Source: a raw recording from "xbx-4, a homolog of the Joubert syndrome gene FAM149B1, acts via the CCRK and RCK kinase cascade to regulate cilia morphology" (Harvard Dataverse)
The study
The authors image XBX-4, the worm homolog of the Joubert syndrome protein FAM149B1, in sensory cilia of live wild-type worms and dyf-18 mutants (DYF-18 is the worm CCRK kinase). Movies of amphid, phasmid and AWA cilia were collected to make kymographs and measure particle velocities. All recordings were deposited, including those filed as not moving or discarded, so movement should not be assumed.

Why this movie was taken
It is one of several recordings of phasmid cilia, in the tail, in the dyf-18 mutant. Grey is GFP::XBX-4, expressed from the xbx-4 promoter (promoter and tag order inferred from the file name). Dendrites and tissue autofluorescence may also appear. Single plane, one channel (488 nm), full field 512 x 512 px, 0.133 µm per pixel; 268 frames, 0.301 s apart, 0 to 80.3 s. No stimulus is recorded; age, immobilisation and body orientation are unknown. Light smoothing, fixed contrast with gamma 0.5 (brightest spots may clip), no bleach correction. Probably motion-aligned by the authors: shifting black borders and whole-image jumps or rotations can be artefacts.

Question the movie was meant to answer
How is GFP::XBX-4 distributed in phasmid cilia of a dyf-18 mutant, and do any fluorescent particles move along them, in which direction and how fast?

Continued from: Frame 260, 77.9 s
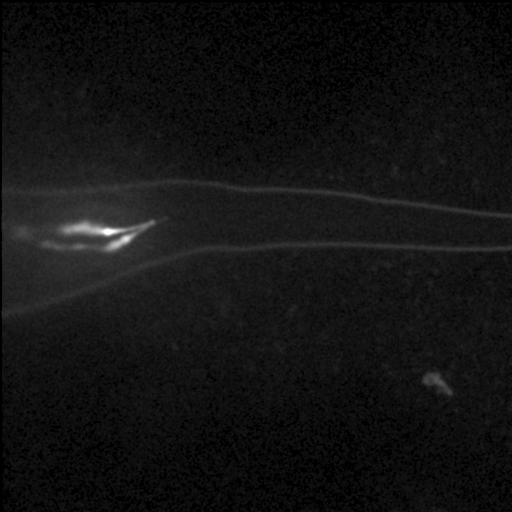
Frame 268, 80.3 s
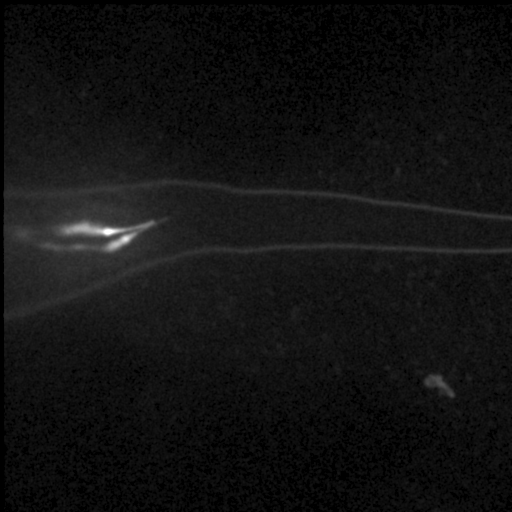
XBX-4 stays concentrated around the ciliary bases and in the distal dendrites to the end of the recording, with no net redistribution over these last 2.4 s. Both proximal foci end where they began. The patch in the weaker neuron's dendrite dims slightly by 80.3 s without moving, while the cuticle shifts by about 0.3 µm relative to the cilia, so a small tilt or defocus explains this best.

The thin distal segment keeps its faint signal on the usual line, slightly brighter and more continuous at 80.3 s, and no moving spot can be followed into it.

Over 80 s, this dyf-18 mutant therefore shows XBX-4 entering the cilia, with a large proximal pool fixed in place and a sparse, fluctuating distal one. Between them, dim particles travelled tipward in the stronger neuron's cilium and the shared bundle, mainly before 34 s and from 44 to 64 s. They moved at 0.1 to 0.2 µm/s within about 3.5 µm of the focus and 0.25 to 0.45 µm/s farther out, slower than wild-type IFT. One possible return movement, near 0.6 µm/s, is too little to count on. One animal without a matched wild type cannot show that losing DYF-18 causes this slowness.

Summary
The phasmid neurons PHA and PHB end in cilia that wild-type IFT motors supply from base to tip and back. In this dyf-18 mutant, GFP::XBX-4 labels two processes, probably PHA and PHB of one side. Most of it sits in the swellings at the dendrite endings and in a compact focus at the posterior end of each, probably near the ciliary base, with more in the distal dendrites. Both foci are present from 0 s and stay in place to 80.3 s. Brightness is not steady: both neurons fade by about a quarter in the first 34 s, brighten together by up to 30% at 34.9–36.7 s and again at 43.3–44.2 s, fade, and rise by about 10% near 73.5 s. The surrounding tissue does not follow, so refocusing plus bleaching is more likely than recruitment.

Beyond the foci the cilia converge, and XBX-4 falls abruptly to a thin extension ending about 2 µm past the continuous bundle throughout. Its signal varies, nearly fading at 31.9 s and brightest at 47.5 s, while its length does not.

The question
Distribution is clear: XBX-4 enters the cilia, is concentrated proximally and is sparse distally. For movement, following every frame reveals dim particles, about 5% above the resident signal, moving tipward in the stronger neuron's cilium and the shared bundle, mainly at 0–34 s and 44–64 s. The clearest goes from 2.7 to 6.1 µm beyond the focus between 5.5 and 17.5 s, speeding up from about 0.2 to 0.45 µm/s. Others creep at 0.1 to 0.2 µm/s within about 3.5 µm of the focus, and some move at about 0.3 µm/s farther out. Single paths are uncertain; their common direction is not, since outward movement at these speeds far exceeds backward movement and is absent beside the cilium. A single return movement, near 0.6 µm/s at 2–6 s, is possible. Wild-type trains run at about 0.75 and 1.2 µm/s (PMC3112216), with slower kinesin-II near the phasmid base (PMC11043347). In the first 33 s, frequent fast trains more than about a tenth brighter than the resident signal should have shown and did not; dimmer ones could be hidden. The weaker neuron's own cilium shows no secure path. Two wild-type recordings and another dyf-18 animal gave no comparable outward paths, but their visible cilia are shorter or noisier, so no effect of losing DYF-18 can be inferred.

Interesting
First, XBX-4 particles are slow and speed up distally. They could be IFT trains with frequent pauses, or XBX-4 binding trains only briefly. Two stalled about 2.9 µm beyond the focus. The slow drift is fairly certain; the carrier is a guess. Imaging XBX-4 with an IFT protein or kinesin-II, in wild type and mutant, would test it.

Second, XBX-4 drops at the same point in the bundle throughout. One cilium may end there, or a thicker region may give way to a thin distal segment. The fixed step is fairly certain; its cause is not. A membrane or tubulin marker with z-stacks would separate structure, abundance and focus.

Third, each neuron holds a compact focus where its cilium begins to narrow. XBX-4 may bind a local structure, or the ending may simply be thicker. The fixed place is clear, but binding is a guess. Transition-zone markers would place the foci, and FRAP would measure exchange that brightness here cannot.

